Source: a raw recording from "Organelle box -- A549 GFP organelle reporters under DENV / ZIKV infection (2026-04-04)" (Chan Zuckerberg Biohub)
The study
Live A549 human lung adenocarcinoma cells, each well carrying one GFP-tagged organelle marker, were imaged in 3D every 6 hours on a spinning-disk confocal, either uninfected or with Dengue or Zika virus. The GOLGA2 line has two wells per condition.

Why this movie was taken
It is one field of many in a systematic collection, not chosen for what it shows. It comes from Zika well B3. Left panel: GFP-tagged GOLGA2, a Golgi apparatus marker, as the archive's maximum projection, which may not span the cells' whole depth. Right panel: label-free phase of the same field, one plane, reconstructed from brightfield. Five frames, at 0, 6, 12, 18 and 24 h after the first; filming began a few hours after virus was added, dose not given. Scale 0.352 µm per pixel. GFP is reduced in size and shown at fixed contrast with gamma 0.7; the brightest parts can saturate. Bleaching, drift and focus are uncorrected. No channel reports which cells are infected, and cells can move, divide or detach unseen between frames. Uninfected and Dengue fields with this marker serve for comparison.

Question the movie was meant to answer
In a Zika-exposed well, what happens, if anything, to the Golgi marker's distribution and brightness and to the cells' appearance over 24 h?

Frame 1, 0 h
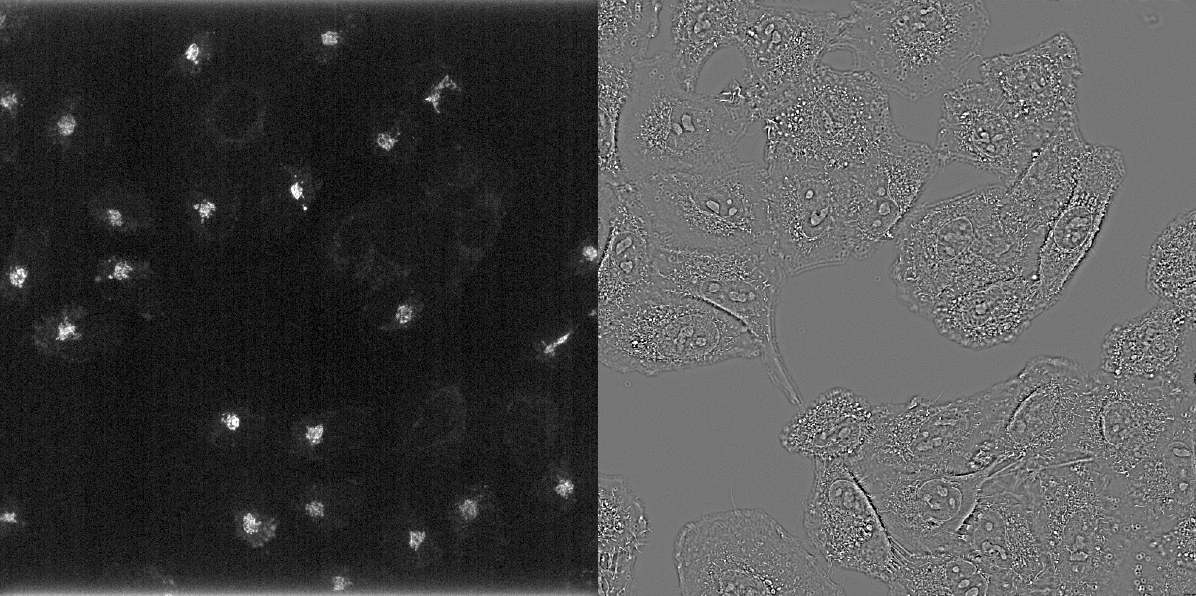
These A549 lung carcinoma cells carry GFP on GOLGA2 (GM130), a matrix protein on the cis face of the Golgi that helps tether incoming ER-derived vesicles and link stacks into a ribbon. In other mammalian cells, dynein gathers those stacks along microtubules near the centrosome, so an interphase cell normally has one compact Golgi beside its nucleus. Zika virus is known to replicate on remodelled ER membranes and send its particles out through the Golgi, where furin matures them in the trans-Golgi network. The experiment asks whether that traffic, or the stress of infection, scatters the ribbon or changes the marker's level.

A few hours after exposure, most labelled cells still have an assembled Golgi: one tight, granular cluster each, with a few drawn out or branched, within the ordinary range for spread cells. Several other cells show only a faint haze outlining a dark nucleus, without a bright cluster. They may express little reporter or hold it diffusely, and one time point cannot tell these apart. The cells lie flat in islands with open gaps, with clear nucleoli and granule-rich cytoplasm, and none is obviously rounding up or blebbing. This is therefore a healthy-looking baseline, though which cells are infected is unknown.

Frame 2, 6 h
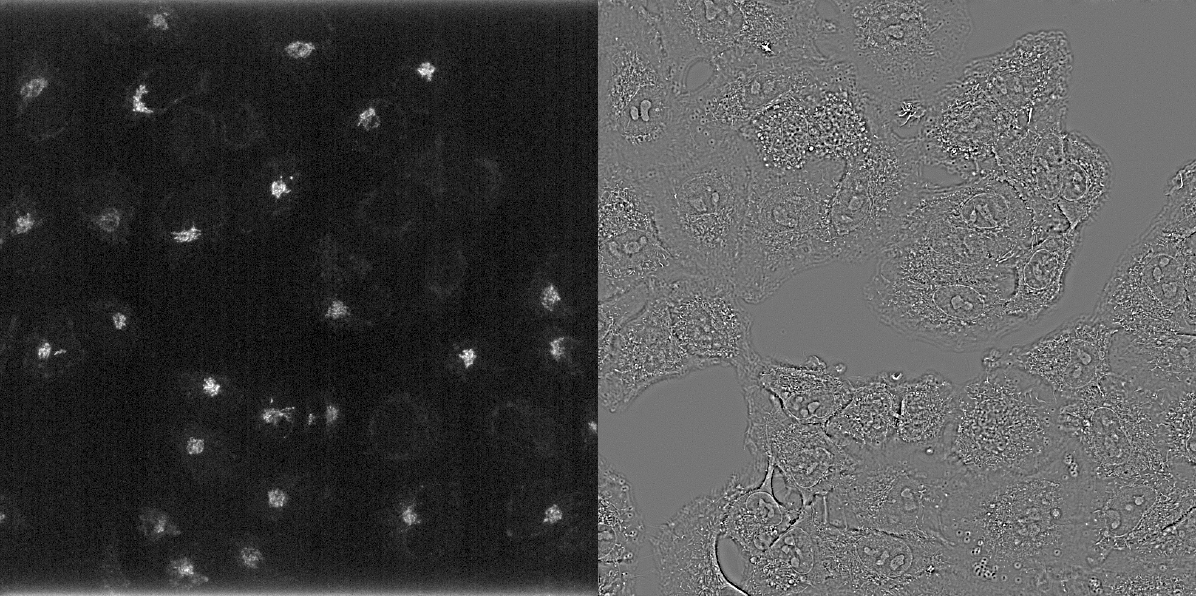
The Golgi ribbon stays assembled in most labelled cells, and the epithelium still behaves like a growing one. Most cells again hold one compact, granular cluster of GOLGA2, a few have drawn-out ones, and one has a short piece detached from its main mass, with no field-wide scattering. The typical cluster is modestly dimmer than at 0 h, but clusters also dim somewhat in the uninfected wells over these hours, so this is no sign of virus.

In the lower island, two small cells abut along a sharp border, their loose Golgi clusters facing each other with a fragment between. They are probably recent daughters: mitotic cells in other systems break up the Golgi and rebuild it, so these fragments need not reflect virus. At the edge of the upper island, two compact cells replace one elongated cell, suggesting another division. Both carry only faint haze, as that cell did, which favours a lasting, inherited reporter state over a passing dispersal.

The cells also shift and spread, and the two islands now meet across part of the gap. One cell looks densely granular, but I see no widespread rounding or detachment, so any infection has not yet visibly disrupted this population.

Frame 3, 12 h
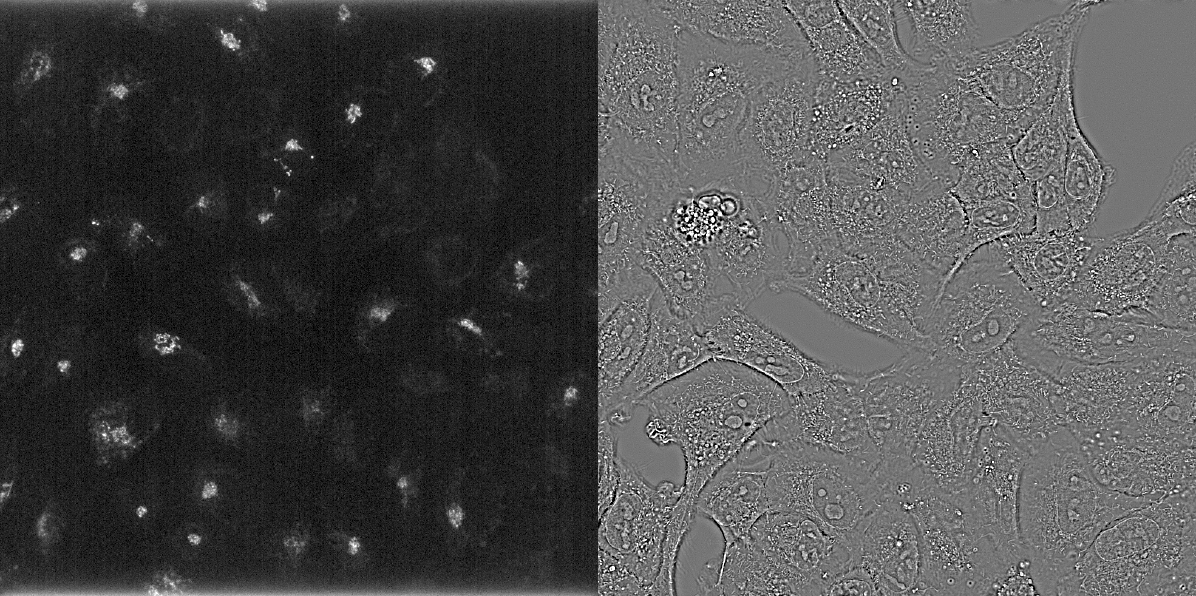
The Golgi is still assembled in most labelled cells, but its organisation now varies more from cell to cell. Many keep a compact GOLGA2 cluster, while several have looser, dimmer ones. The clearest case is a broad cell at the edge of the lower gap, whose cluster has opened into pieces with fine puncta spread around it. Its ribbon has probably partly unlinked, through infection, stress, recent division or simply flattening as the cell spreads. In the upper island, a trail of fragments lies between two clusters, which could be neighbouring cells' Golgis or one divided Golgi.

One cell or cell remnant is now rounded and packed with refractile vesicles and blebs, probably dying. Bright GOLGA2 specks and a loose cluster lie in or beside it, but I cannot assign them to it. A lone death also fits ordinary turnover. Around it the sheet keeps spreading: the islands have joined and the gap between them is down to a slit, so there is no population-wide damage.

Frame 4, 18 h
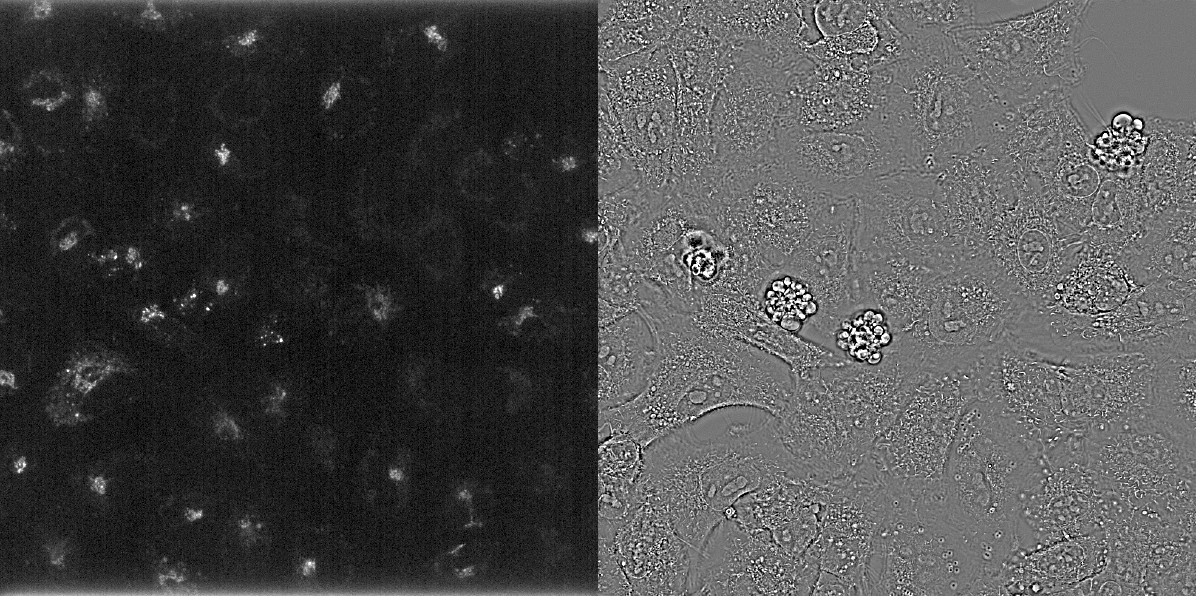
Cell death has become more than an isolated event: four blebbed bodies, three of them tight bunches of blebs, against one at 12 h. This form strongly suggests apoptosis, and two uninfected fields show no comparable bunches at this hour. Each body overlies scattered GOLGA2 specks (faint in the one by the upper gap) rather than a compact cluster, so the specks near the 12 h body were probably its own. In other cells, caspases cleave several golgins, and the Golgi comes apart during apoptosis (PMC4635215), so here fragmentation may be part of dying. A densely granular cell nearby has drawn in its edges and carries a few blebs, yet a bright compact cluster lies over it, so some cells may contract before the ribbon breaks up.

The broad cell beside the lower gap differs. Its Golgi has opened further into a loose meshwork and dispersed puncta, yet it stays flat and unblebbed, so its ribbon can unlink without visible death.

Most other labelled cells keep compact or modestly loosened clusters, and the sheet has almost closed the slit. The typical cluster, however, now holds clearly less GOLGA2 signal than at 0 h, and the uninfected fields fall less. Infection is plausible, but not a given: in one study wild-type A549 sheets survived low-dose Zika, while cells lacking the RNA sensor RIG-I died with shrinkage and blebbing (PMC7349056).

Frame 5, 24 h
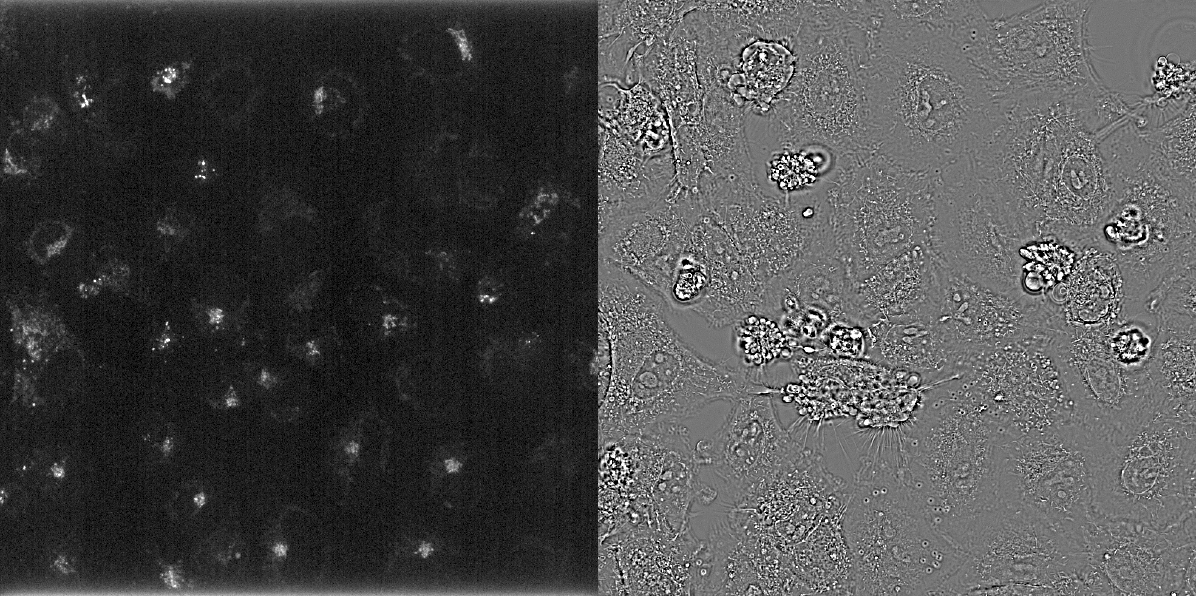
Cell death is now spreading through the sheet: about ten rounded or blebbed bodies replace the four at 18 h. A large granular cell, or adjoining pair, in the middle of the field has pulled in its edges, leaving fine retraction fibres still attached to its surroundings. That fits adhesion loss and actomyosin contraction early in apoptosis, though only six-hourly snapshots show it.

GOLGA2 over this retracting mass still forms two gathered clusters, and a rounded cell with blebs at its edge also overlies a gathered one, whereas several fully blebbed bodies overlie only bright specks or little signal. Collapse of the cell may therefore begin before the Golgi fully breaks up. Conversely, the broad cell's Golgi has spread further into a mesh and puncta while the cell remains flat, so dispersal and death need not coincide.

Many flat cells keep compact clusters, but these are generally dimmer: the typical cluster holds about 35 to 45% less GOLGA2 signal than at 0 h, against about 10 to 20% less in two uninfected fields. Those fields, still spreading, hold only about two granular or blebbed bodies each. The rising toll and dimming therefore go with virus exposure and fit Zika cytopathic effect, though nothing here shows which cells are infected.

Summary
In A549 cells, GOLGA2 helps tether vesicles and link Golgi stacks into a ribbon, which microtubule motors normally hold near the nucleus. Zika is known to replicate on ER membranes and to send its particles out through this organelle. At 0 and 6 h most labelled cells kept one compact Golgi cluster, and the islands spread and probably gained daughter cells. By 12 h the islands had joined, several clusters were looser, one broad cell's Golgi had begun to open, and one rounded, vesicle-packed body had appeared. At 18 h four blebbed bodies overlay scattered GOLGA2 specks, as expected if the ribbon breaks up during apoptosis. By 24 h there were about ten rounded or blebbed bodies, and a central cell or pair had retracted, leaving fibres attached to its surroundings. Many flat neighbours still held compact, though dimmer, clusters. The population therefore went from spreading to progressive, patchy death, with Golgi changes that varied between cells.

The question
The movie answers what happened, and the comparison fields partly answer why. Clusters were mostly compact at 0 and 6 h, some loosened or dispersed from 12 h, and specks lay over blebbed bodies at 18 and 24 h, while deaths rose from none obvious to about ten. There was no field-wide scattering. The typical cluster lost about 35 to 45% of its GOLGA2 signal by 24 h. Two other Zika fields, one from the second well, fell by a similar amount, against about 10 to 20% in two uninfected fields. Clusters did not blur, and the uninfected fields limit how much bleaching can explain, so the Golgi probably holds less reporter in the exposed wells. Whether it is made more slowly, lost or spread too thinly to see is unknown.

Death also goes with exposure: the uninfected fields, still filling in, ended with about two granular or blebbed bodies each, while a Dengue field and the same-well Zika field held several. The Dengue field's clusters dimmed only about as much as the uninfected ones, so dimming need not follow death. No channel marks infection and these are few fields from one experiment, so a direct effect of virus in any given cell remains unproven.

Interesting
1. Golgi dispersal without visible death. What appears to be the same broad cell spreads its Golgi from 12 to 24 h, roughly doubling its extent without losing total GOLGA2 signal, yet stays flat. In Vero and BHK-21 cells, Zika and Dengue disperse GM130 by 48 h as part of a Golgi stress response (PMC8648732). Uninfected fields also contain large cells with loose Golgi rings, so spreading or altered microtubules remain alternatives. The dispersal is clear; its cause is unknown. Stain for Zika envelope or NS proteins, tubulin, TFE3 and a trans-Golgi marker.

2. Retraction with a gathered Golgi. A contracted granular cell at 18 h, and the retracting mass and a bleb-edged rounded cell at 24 h, overlie gathered clusters, whereas several blebbed bodies overlie only specks. Contraction may precede ribbon breakup in some cells. Confidence is low to moderate, because the clusters could belong to cells above or below. Image every few minutes with a caspase reporter, with and without a caspase inhibitor.

3. Clustered deaths. At 18 h three of four bodies lie close together, and at 24 h several sit around the retracting mass. Local viral spread, death signals from neighbours, or dead bodies drifting together could explain this. Confidence is low to moderate. Test death spacing against chance across many fields, and add virus staining or neutralising antibody after entry.

